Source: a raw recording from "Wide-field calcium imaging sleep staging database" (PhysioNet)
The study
A collection of widefield GCaMP recordings from 12 mice, taken at 16.81 Hz and scored by the authors in 10 s epochs as wake, NREM sleep, REM sleep or artefact. It is a sleep-staging resource.

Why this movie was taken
It is one recording of many, from mouse Ms6; no stimulus or treatment is stated. The minute was picked from its file to include a change of scored state if there was one, not for what it shows, so it may be uneventful. The authors' scores are NREM for 0-30 s and REM for 30-60 s. The view is live imaging of the whole dorsal cortex, front apparently up; single cells are not resolved. Grey level reports the processed GCaMP calcium signal: mid-grey is baseline, white +1.3%, black -1.3%; outside the brain is black. The whole-brain mean appears to have been removed, so shared slow waves are hidden and regions can look opposed. There are 504 frames over 60 s, each the mean of 2 (about 0.12 s per frame). Enlarged 4-fold; one contrast throughout, set for this movie alone; scale not recorded.

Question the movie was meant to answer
How is calcium activity distributed over the dorsal cortex through this minute, and does its pattern or timing differ between the scored states?

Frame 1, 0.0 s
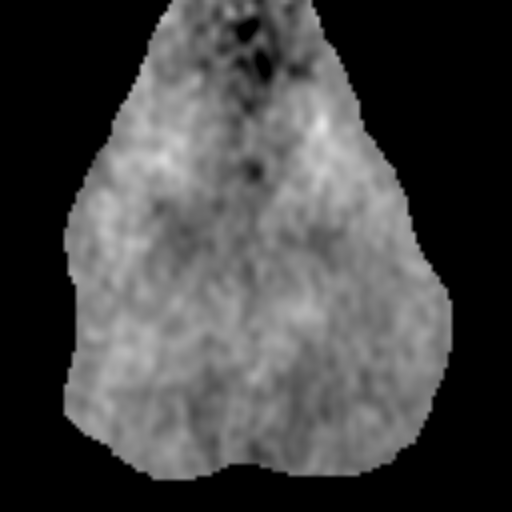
The dorsal cortex of mouse Ms6 is scored as NREM sleep here, and its calcium activity is modestly uneven but roughly mirrored across the midline. GCaMP rises when calcium enters active neurons, so each point pools the spiking and synaptic activity of many cells and their processes. Motor and frontal areas lie anteriorly, somatosensory cortex laterally, retrosplenial cortex along the posterior midline and visual cortex on either side of it. Thalamic input and corticocortical axons link these areas, and callosal fibres join the hemispheres.

In NREM, other work shows cortical neurons alternating between active and silent periods, producing slow waves that often travel. In REM, cholinergic drive rises while noradrenergic and serotonergic drive falls, and slow waves generally weaken. The recording asks whether regional patterns change between these states.

At this instant lateral frontal and anterior sensorimotor cortex sits above the brain-wide mean on both sides, while paired patches of more medial parietal or sensorimotor cortex and posterior paramedian cortex sit below it. Such pairing probably reflects callosal or shared thalamic drive. Because the mean is removed, "below" need not mean silent. The sharp dark spots at the frontal midline are more likely vessels or poor signal than neuronal inhibition. One frame cannot show slow-wave timing.

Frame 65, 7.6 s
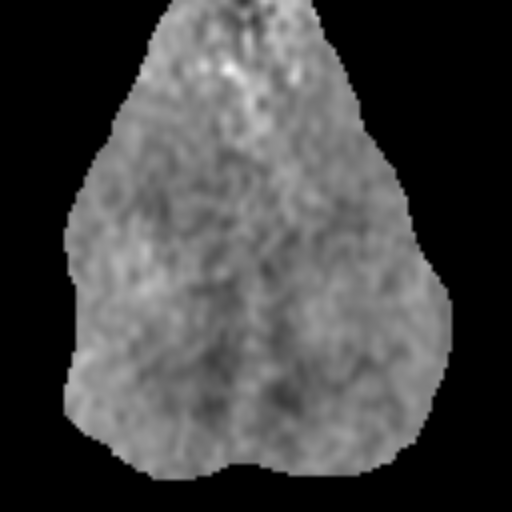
During this NREM stretch, the posterior paramedian cortex (retrosplenial and probably medial visual areas) stays less active than the rest of the dorsal cortex, about 0.4% below the brain-wide mean, while the areas in front of it fluctuate. The low is present in nearly every frame and is usually deeper in the second hemisphere, most clearly at 2.5-3.8 s. At 5.1 s a broad bilateral parietal-somatosensory band is relatively high while lateral frontal cortex has lost its early lead; the paired posterior patches are plain again at 6.3 s and weaker at 7.6 s.

In other mouse NREM recordings retrosplenial cortex is the least active dorsal area on average, and cortical activity swings between a posterior-high, REM-like layout and its opponent (PMC9653484). This stretch resembles the opponent layout. Callosal or thalamic input probably keeps the hemispheres similar but not locked. Mean removal means the posterior low could instead reflect stronger activity elsewhere, and travel direction is unresolved.

The frontal-midline spots are not fixed dark marks, as I implied: they flip to bright by 6.3 s in a branching, vessel-like pattern, probably residual blood-volume or motion signal rather than neuronal firing.

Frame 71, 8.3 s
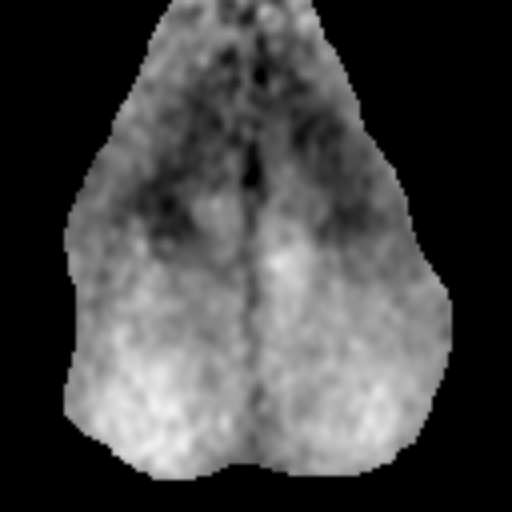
The cortex splits into two opposed halves within about half a second: frontal-motor and anterior sensorimotor areas fall well below the brain-wide mean, while posterior cortex, most strongly the probable visual areas, rises above it. The posterior lows seen earlier are still present at 7.8 s. The frontal drop appears mainly in one hemisphere at 7.9 s, is bilateral by 8.0 s, and deepens as posterior cortex brightens from 8.1 to 8.3 s. A medial sensorimotor-parietal patch also rises, more strongly in one hemisphere.

This is the strongest reorganisation so far and fits a NREM slow wave reaching regions at different phases. Frontal networks may be entering a silent period, posterior networks an active one, or both; mean removal cannot separate these. Callosal and thalamic coupling probably keeps the pattern paired. The areas change largely in place, so a travelling front is not established.

The narrow dark midline at 8.3 s probably reflects the sagittal sinus or motion, not neuronal silence.

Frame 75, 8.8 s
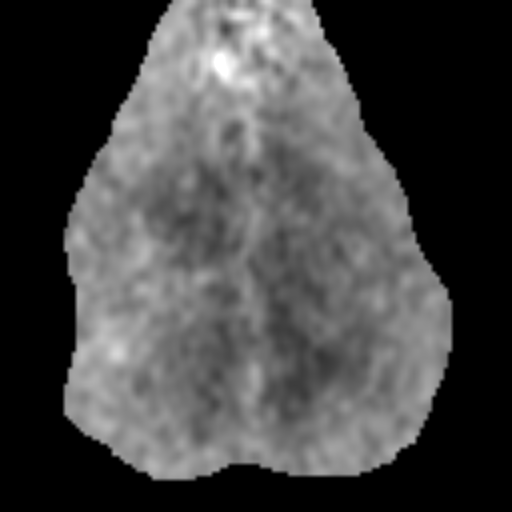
The front-back opposition dissolves within about half a second, and the relative low shifts from lateral frontal-motor cortex to medial and posterior cortex. Both frontal bands stay low through 8.6 s, when the low also reaches back into parietal-somatosensory cortex, more clearly in one hemisphere, while the probable visual areas remain high. Between 8.6 and 8.8 s the visual rise and the frontal low fade together. By 8.8 s the anterior frontal areas have returned near the brain-wide mean, leaving medial sensorimotor and retrosplenial-medial visual cortex low, the latter more strongly in one hemisphere.

Slow waves in other recordings travel either front to back or back to front, depending partly on brain state (PMC5401891). Here frontal and visual areas change in step to within about one frame, so the exchange looks like two networks alternating in place, not a silent period moving backward. Mean removal would itself push them into opposition, and a front crossing the cortex in under 0.12 s would be missed.

The dark midline has gone and a bright frontal-midline spot appears, supporting a vascular or motion origin for both.

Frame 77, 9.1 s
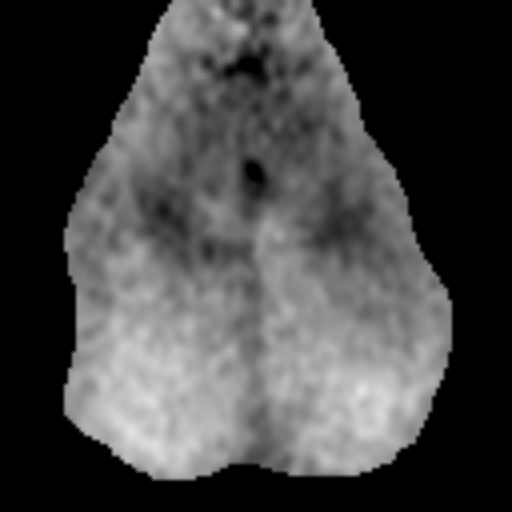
The posterior cortex swings back above the brain-wide mean within about a quarter of a second, restoring the front-back opposition seen at 8.3 s. At 8.9 s the posterior paramedian lows are already weaker, while paired lateral sensorimotor patches, probably limb somatosensory cortex, stand out as low. By 9.1 s these patches have deepened and medial frontal cortex has dropped too, while visual and parietal areas are broadly high on both sides.

Two posterior highs about 0.8 s apart would suit NREM slow-wave (delta) timing, with posterior neurons probably re-entering an active period. The layout differs, though: the anterior low is now centred on sensorimotor and medial frontal cortex, while lateral frontal areas stay near the mean.

The dark midline returns with the posterior rise, and the frontal-midline spot flips to dark. Vessels lacking neurons might look dark whenever a shared cortical rise is subtracted, but motion or blood volume remain possible.

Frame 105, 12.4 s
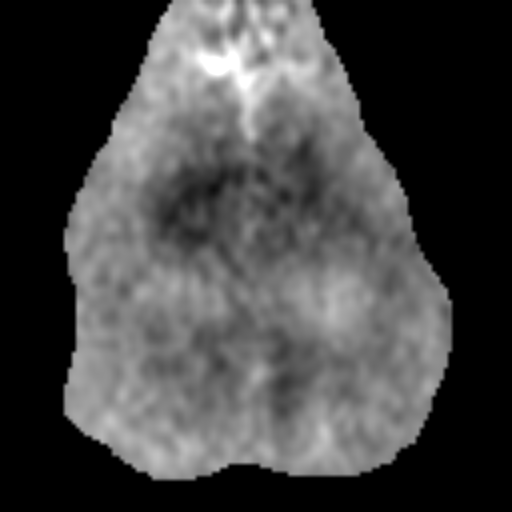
The visual cortex keeps pulsing at a delta rhythm, while frontal-motor and sensorimotor areas stay low underneath it. At 9.7 s the front-back opposition has collapsed and the posterior paramedian lows are back. Bilateral visual highs then recur near 10.1, 10.7, 11.4 and 12.0 s, about 0.6-0.7 s apart, and fade between them, as at 11.1 and 11.8 s. The frontal and limb lows deepen with each visual high and ease between highs, but they no longer return to the mean after 10.0 s. By 12.4 s the low has contracted onto sensorimotor cortex as weak paramedian lows reappear.

The pulses suit NREM active periods shared by both visual cortices, probably through callosal and thalamic coupling, with no lag to the frontal dips. Mean removal will exaggerate those dips, but the lasting anterior low between visual highs suggests that sensorimotor networks are less active than the rest for over 2 s. Two time scales are therefore superimposed: fast delta cycles and a slower regional bias.

The branching frontal-midline vessel stays bright from 10.7 s, whereas the midline behind it still dims with most visual highs. Subtraction of a shared cortical rise suits the midline; slow blood-volume change could add to the branch.

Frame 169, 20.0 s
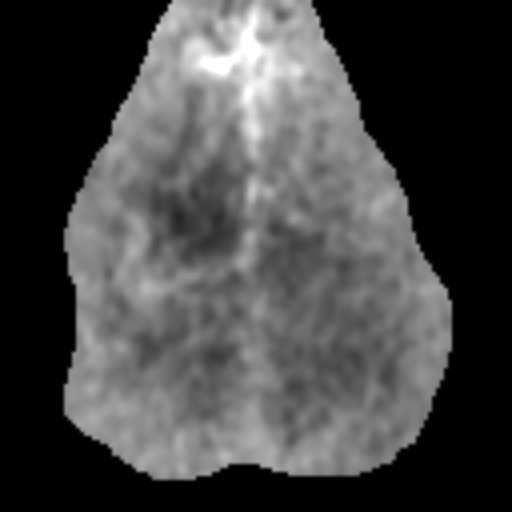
Still scored NREM, the cortex trades one layout for another: frontal-motor cortex recovers at about 15.6 s just as visual and paramedian cortex loses its lead, while limb sensorimotor cortex stays low throughout. Paired frontal-motor and sensorimotor lows persist at 13.7 s and deepen by 14.9 s with a last weak visual pulse. The contrast largely dissolves by 16.2 s. Frontal-motor cortex then lies mostly above the mean until about 18.3 s, with medial sensorimotor, parietal and posterior cortex low. Sensorimotor cortex deepens again by 18.7 s, and at 20.0 s is deepest in one hemisphere, alongside broad posterior lows.

The layouts last seconds, much longer than one delta cycle, and the visual delta pulses weaken when the posterior lead ends. This suits the reported NREM swing between a posterior-high, REM-like layout and its opponent (PMC9653484). Frontal and posterior networks are probably trading thalamic or corticocortical drive, with callosal coupling loose enough for one hemisphere to differ, though mean removal could contribute.

The midline brightens along nearly its whole length by 20.0 s, probably the sagittal sinus appearing bright because a shared cortical fall was subtracted, though blood volume or motion could contribute.

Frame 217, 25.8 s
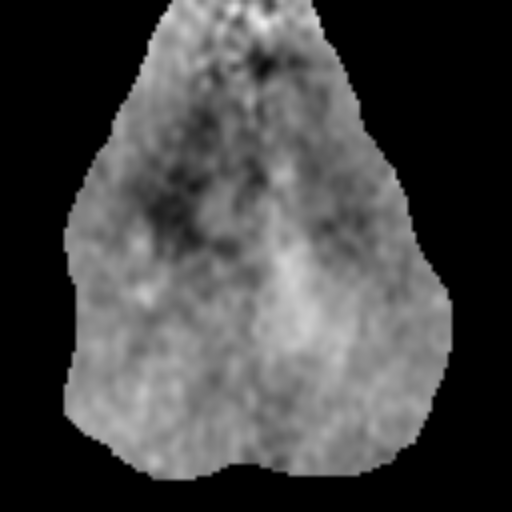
The posterior paramedian cortex reaches its deepest sustained NREM low at about 24-25 s, then climbs back to the brain-wide mean within about half a second. Before that, frontal-motor and sensorimotor cortex is low mainly in one hemisphere at 21.0 s, while medial parietal cortex is slightly high in the other. By 21.9 s sensorimotor, parietal and visual areas are low on both sides, with frontal cortex relatively high; this contrast fades through 23.9 s. Paired retrosplenial-medial visual lows, about 0.5% below the mean, stand out at 24.8 s and are still deep at 25.2 s. By 25.8 s they have gone, and the anterior low has returned, again deepest in the first hemisphere and opposite a medial parietal high.

The whole layout therefore turns from posterior-low to anterior-low, probably as posterior networks regain drive while frontal networks lose it. NREM commonly swings between these layouts (PMC9653484), so one turn does not by itself mark a state change. The repeated anterior asymmetry suggests local silent periods that callosal input does not fully synchronise, although uneven signal quality could contribute.

The midline brightens alongside the broad low at 21.9 s, which again fits subtraction of a shared cortical fall, though blood volume or motion remain possible.

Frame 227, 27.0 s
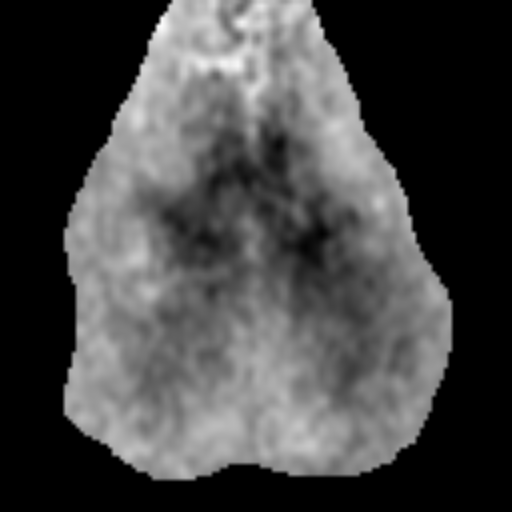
The medial motor and limb sensorimotor cortex drops together on both sides, ending the one-sided pattern, while the posterior paramedian cortex begins to rise above the brain-wide mean. The first hemisphere's anterior low weakens to small paired lateral sensorimotor lows by 26.1 s and is faint at 26.4 s, when the opposite medial parietal high has gone. It returns mainly in that hemisphere at 26.6 s and fades again by 26.7 s. By 27.0 s a much deeper low joins medial frontal and sensorimotor areas across the hemispheres, reaching further into parietal cortex on the second side. Paramedian retrosplenial-medial visual cortex, which hovered near the mean to 26.8 s, is now about 0.4% above it on both sides.

The asymmetric lows, about 0.8 s apart, suit NREM delta timing. Callosal or shared thalamic input has probably now brought both medial networks into a silent period together, although relatively greater activity laterally and posteriorly could contribute. The layout is the REM-like one, with retrosplenial cortex opposed to sensorimotor cortex, that other work finds during NREM and more often just before REM (PMC9653484). Because the second hemisphere now drops as deeply, uneven signal quality is a weaker explanation for the earlier asymmetry.

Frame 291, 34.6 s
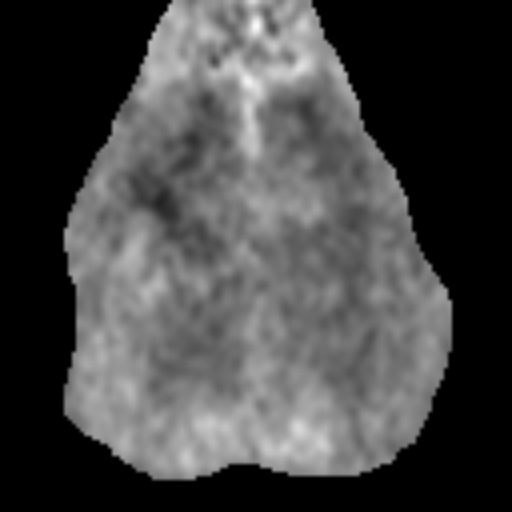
The posterior paramedian cortex, low for most of NREM, holds above the brain-wide mean in every frame of this stretch, from 3 s before the scored NREM-REM boundary to 4.6 s after it. Retrosplenial and medial visual cortex averages about 0.4% high on both sides, while sensorimotor and parietal cortex carries a paired low to 32.4 s, usually deeper in the second hemisphere's parietal areas. From 33.3 s hindlimb and parietal cortex recovers about half of this drop, but frontal-motor and forelimb areas stay about 0.5% low. The low shifts forward without lifting, although the last frame looks flat.

Nothing jumps at 30 s. The score is set in 10 s epochs, and in other mice this occipital-high, sensorimotor-low layout becomes commoner over the 20 s before REM and then dominates it (PMC9653484). The cortex has therefore probably entered a REM-like pattern before the scored onset. Rising cholinergic drive and pontine-geniculate input to occipital cortex are possible causes, but neither is recorded here.

The midline is bright at 28.3, 30.8 and 32.1 s yet faint at 29.5 s despite a similarly deep low, so subtraction alone explains it poorly; blood volume or motion probably contributes.

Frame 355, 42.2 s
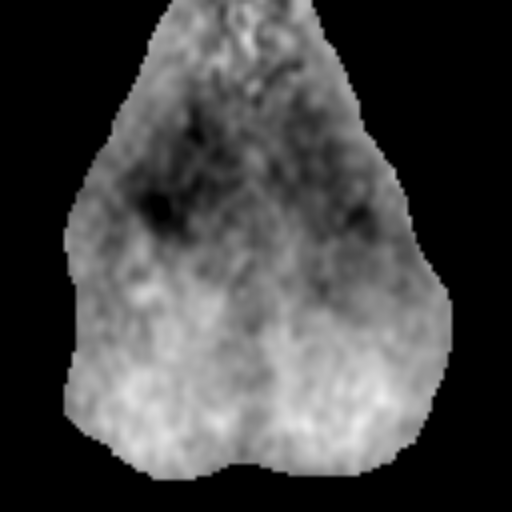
The posterior paramedian cortex strengthens in scored REM and stays above the brain-wide mean in every frame, while limb sensorimotor cortex stays below it. Retrosplenial and medial visual cortex averages about 0.5% high and reaches about 0.8% near 38 s. The paired sensorimotor low spreads through parietal cortex by 38.4 s and is deeper in the second hemisphere at 39.7 s. By 40.9 s it contracts to sensorimotor areas, then deepens through frontal-motor cortex at 42.2 s, most strongly in the first hemisphere's lateral sensorimotor patch, as visual and nearby parietal areas rise broadly on both sides.

This is the layout reported in other mouse REM recordings, where retrosplenial cortex is the most active dorsal area and motor cortex is suppressed (PMC9653484). Cholinergic and thalamic drive could favour it. NREM showed related opposition at 8.3 and 10.7 s, but that was centred on lateral visual areas, with paramedian cortex rising less and not continuously. The narrow midline strip between the paramedian patches is probably the sagittal sinus, so its near-mean signal says little about retrosplenial neurons. Mean removal still leaves open how much of the contrast is posterior gain or anterior loss.

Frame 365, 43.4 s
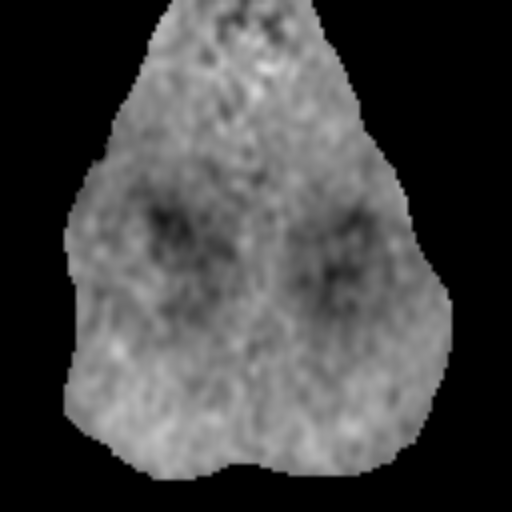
The limb sensorimotor cortex, as I judge the area, stays below the brain-wide mean throughout this scored REM interval, while its frontal and parietal neighbours change within fractions of a second. Frontal-motor cortex partly recovers at 42.5 s as the low reaches back into parietal areas, then drops again on both sides at 42.6 s, when visual cortex peaks. Visual activity fades by 42.8 s and the frontal low lifts first in the second hemisphere. Parietal cortex is relatively high at 43.1-43.2 s, leaving paired lateral sensorimotor lows. By 43.4 s frontal cortex is near the mean and parietal areas are low again.

A persistent sensorimotor low with faster changes around it would suit sustained reduced drive to limb networks in REM, perhaps through less thalamic or sensory feedback. However, similar reversals within a second occurred in NREM, so this is not a distinct REM rhythm; theta is too fast to resolve here.

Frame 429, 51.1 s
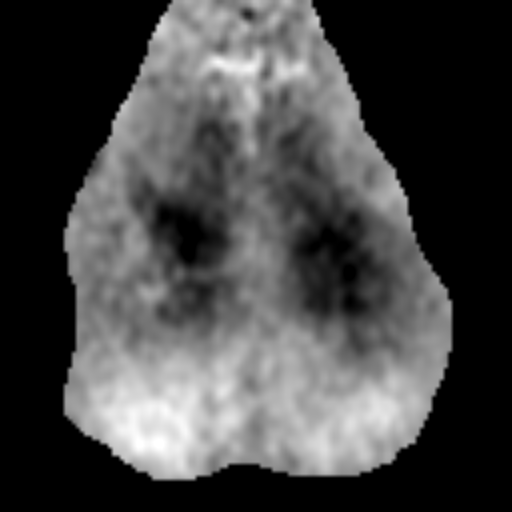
The posterior paramedian cortex loses its lead for about two seconds in REM and then regains it, while limb sensorimotor cortex stays below the brain-wide mean in nearly every frame. Retrosplenial-medial visual activity sinks from 43.4 s to the mean at about 47-49 s, though more lateral visual cortex remains slightly high. The sensorimotor low extends into frontal-motor areas at 44.7 s, then spreads through parietal cortex at 45.9 s, more widely in the second hemisphere. It contracts by 47.2 s and is weakest at 48.5 s, clearest then in the first hemisphere. Paired lows deepen again from 49.7 s and reach medial frontal-motor cortex by 51.1 s, as visual and paramedian cortex rise strongly, visual cortex more in the first hemisphere.

Sensorimotor quiet continues without a posterior lead, so the two are not simply mirror images made by mean removal. Posterior REM drive probably comes in surges lasting seconds, perhaps with phasic pontine and thalamic input, whereas reduced limb drive is steadier. Other mouse REM recordings link occipital activation to pontine waves and eye movements (PMC9653484); neither is recorded here.

The frontal-midline vessel pattern stays bright from 44.7 s through these reversals, favouring slow blood-volume change or motion over mean subtraction alone.

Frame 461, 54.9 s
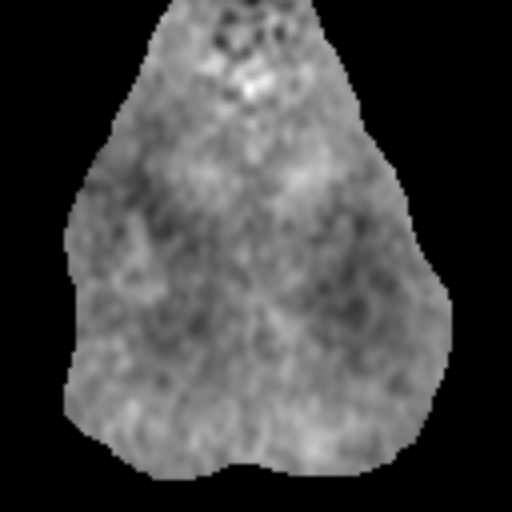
The medial frontal-motor cortex climbs above the brain-wide mean by the end of this REM stretch, while limb sensorimotor cortex stays low and the posterior lead shrinks. The paired low is deep to 51.7 s. Hindlimb areas then ease from about 1% to 0.6% below the mean, and visual and paramedian cortex loses roughly half of its surge but stays high. The flatter frame at 53.0 s is momentary, since the opposition is plain again within a few tenths of a second. Frontal-motor cortex crosses the mean near 54.4 s, and by 54.9 s is modestly high, more so in the second hemisphere, leaving lateral sensorimotor and parietal lows.

Medial motor networks have probably regained drive before limb areas, though a fall elsewhere could contribute through mean removal. Motor and limb cortex are therefore not suppressed as one block in REM.

The narrow oblique low in the first hemisphere lies in the same place in other recordings of this mouse and reverses to bright on waking, so it probably follows a vessel or skull suture, not a cortical subregion. The frontal-midline vessel pattern breaks up between 54.3 and 54.9 s, so slow blood-volume change alone, which I favoured, is less likely; motion or subtraction probably contributes.

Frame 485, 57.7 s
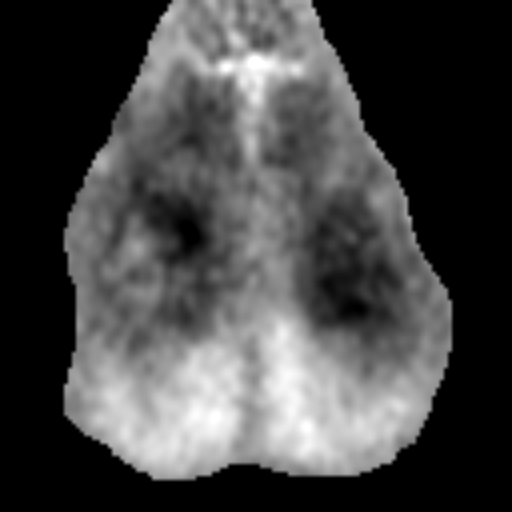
The retrosplenial and visual cortex surges in scored REM, roughly doubling its lead within a third of a second, as the frontal-motor recovery ends. Limb sensorimotor and adjoining parietal cortex is low in every 0.5 s average before this, with medial frontal-motor cortex slightly high, narrowing at 56.3 s and deepening by 56.8 s. Paramedian cortex is already high and climbing, from about 0.25% at 55 s to 0.5-0.6% by 57 s. Between 57.4 and 57.7 s it jumps to about 1.1% on both sides, while frontal-motor areas swing from the mean to about 0.4% below it.

The limb low deepens before the posterior surge, so the surge alone does not create it. Cholinergic, thalamic or pontine-wave input could drive such a fast occipital rise, and other mouse REM recordings show occipital activation with pontine waves (PMC9653484), but none of these is measured here. The simultaneous frontal drop may be partly produced by mean removal.

The frontal-midline vessels are bright while the posterior midline is relatively dark at 57.7 s, so one shared subtraction effect cannot explain both.

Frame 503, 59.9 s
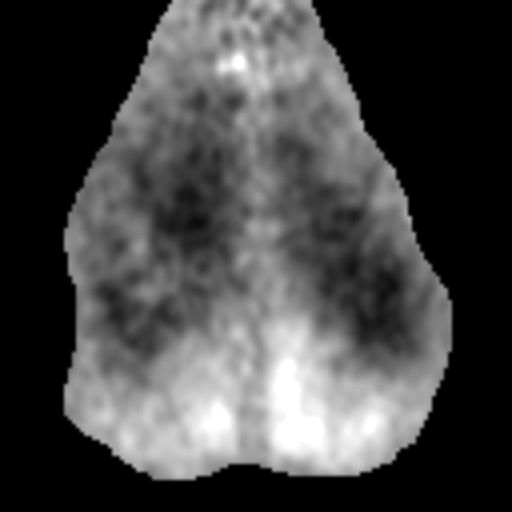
The retrosplenial and visual cortex holds its highest activity of the movie from 57.6 s, with paramedian cortex about 1% above the brain-wide mean and never below 0.8%. It dips slightly at 58.8 s, then recovers to its strongest level by 59.9 s, a little higher in the second hemisphere.

Sensorimotor networks are less steady. The second hemisphere's low shrinks to a posterior-lateral patch by 58.4 s while the first stays deep; both weaken by 58.8-59.2 s, then re-form by 59.9 s across medial motor and more lateral, probably barrel, cortex. Posterior drive, perhaps cholinergic and thalamic, therefore outlasts sensorimotor fluctuations, and callosal coupling remains loose.

This caps a scored-REM stretch in which paramedian cortex led almost throughout, apart from about 47-49 s. NREM showed front-back opposition too, but with retrosplenial cortex mostly below or near the mean until just before the scored change. So this minute suggests that REM differs by sustained retrosplenial recruitment beside visual cortex, with sensorimotor cortex quiet, and not by a single momentary pattern. Mean removal still hides whether posterior neurons gained activity or others lost more.

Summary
The mouse's dorsal cortex works as linked, mostly mirrored networks. Thalamic and corticocortical input drives each area, and callosal axons loosely couple the hemispheres. GCaMP here reports each area's activity relative to the brain-wide mean, so "low" need not mean silent.

In scored NREM (0-30 s), the cortex swings between two layouts, each lasting seconds. Posterior paramedian cortex (retrosplenial and medial visual) is low at 0-8 s. From 8 to 15 s visual cortex leads against frontal-motor and limb cortex, pulsing every 0.6-1.0 s early in the bout. Frontal-motor cortex leads at about 16-18 s, and paramedian cortex is lowest at 24-25 s. The delta-rate pulses suit active and silent periods; frontal and visual areas change in step, so no travelling wave was found.

Paramedian cortex then turns. It reaches the mean by about 25.8 s, stands above it by 27.0 s, and stays there through scored REM except at about 47-49 s, peaking at 57.6-59.9 s. Limb sensorimotor cortex stays low from 27 s to the end, with parietal and frontal-motor areas joining or leaving it. Cholinergic, pontine and thalamic drive could explain the posterior rise, but none was measured.

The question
The movie answers this fairly well for one transition. Activity is regional and roughly bilateral, organised as sensorimotor-frontal against posterior cortex in both states. The balance differs: NREM alternates, whereas REM mostly holds the posterior-high, sensorimotor-low layout, including retrosplenial cortex. Other mouse recordings report the same: NREM alternates about equally between this layout and its opponent, and REM is dominated by it (PMC9653484). The turn here starts about 5 s before the scored boundary; nothing jumps at 30 s. Visual delta-rate pulsing is strongest at 8-15 s and about half as large in REM, but it was equally weak elsewhere in NREM. Another recording of this mouse shows the paramedian rise about 3 s after its scored REM onset, and a third loses it around waking; in a second mouse it begins well within scored NREM and fades during scored REM, so layout and score need not coincide. Theta is unresolvable, and shared slow waves are hidden.

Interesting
1. The retrosplenial cortex changes sides before the REM score (25-27 s), where NREM posterior highs had been mainly visual. Occipital activity might help trigger REM; elsewhere, inhibiting it suppressed the NREM-to-REM transition (PMC9653484). I am fairly confident of the turn, not of its cause. Align many onsets without mean removal, with theta and pontine waves recorded.

2. The limb sensorimotor low continues when the posterior lead lapses (47-49 s) and when frontal-motor cortex recovers (54.5-57 s). Limb networks might lose thalamic or sensory drive separately. Confidence is moderate, partly because an oblique vessel or suture crosses the forelimb area and blood volume rises in sleep (PMC7758068). Add muscle and thalamic recordings, and map limb areas by stimulation.

3. The hemispheres come apart, as in the one-sided anterior lows near 20-21 and 25.5-26.5 s and the stronger first-hemisphere visual surge at 51 s, while paramedian cortex stays closely matched. Local silent periods or loose callosal coupling could explain this; uneven signal or blood volume could too. Confidence is moderate. Use haemodynamic-corrected imaging, bilateral electrodes and callosal silencing.

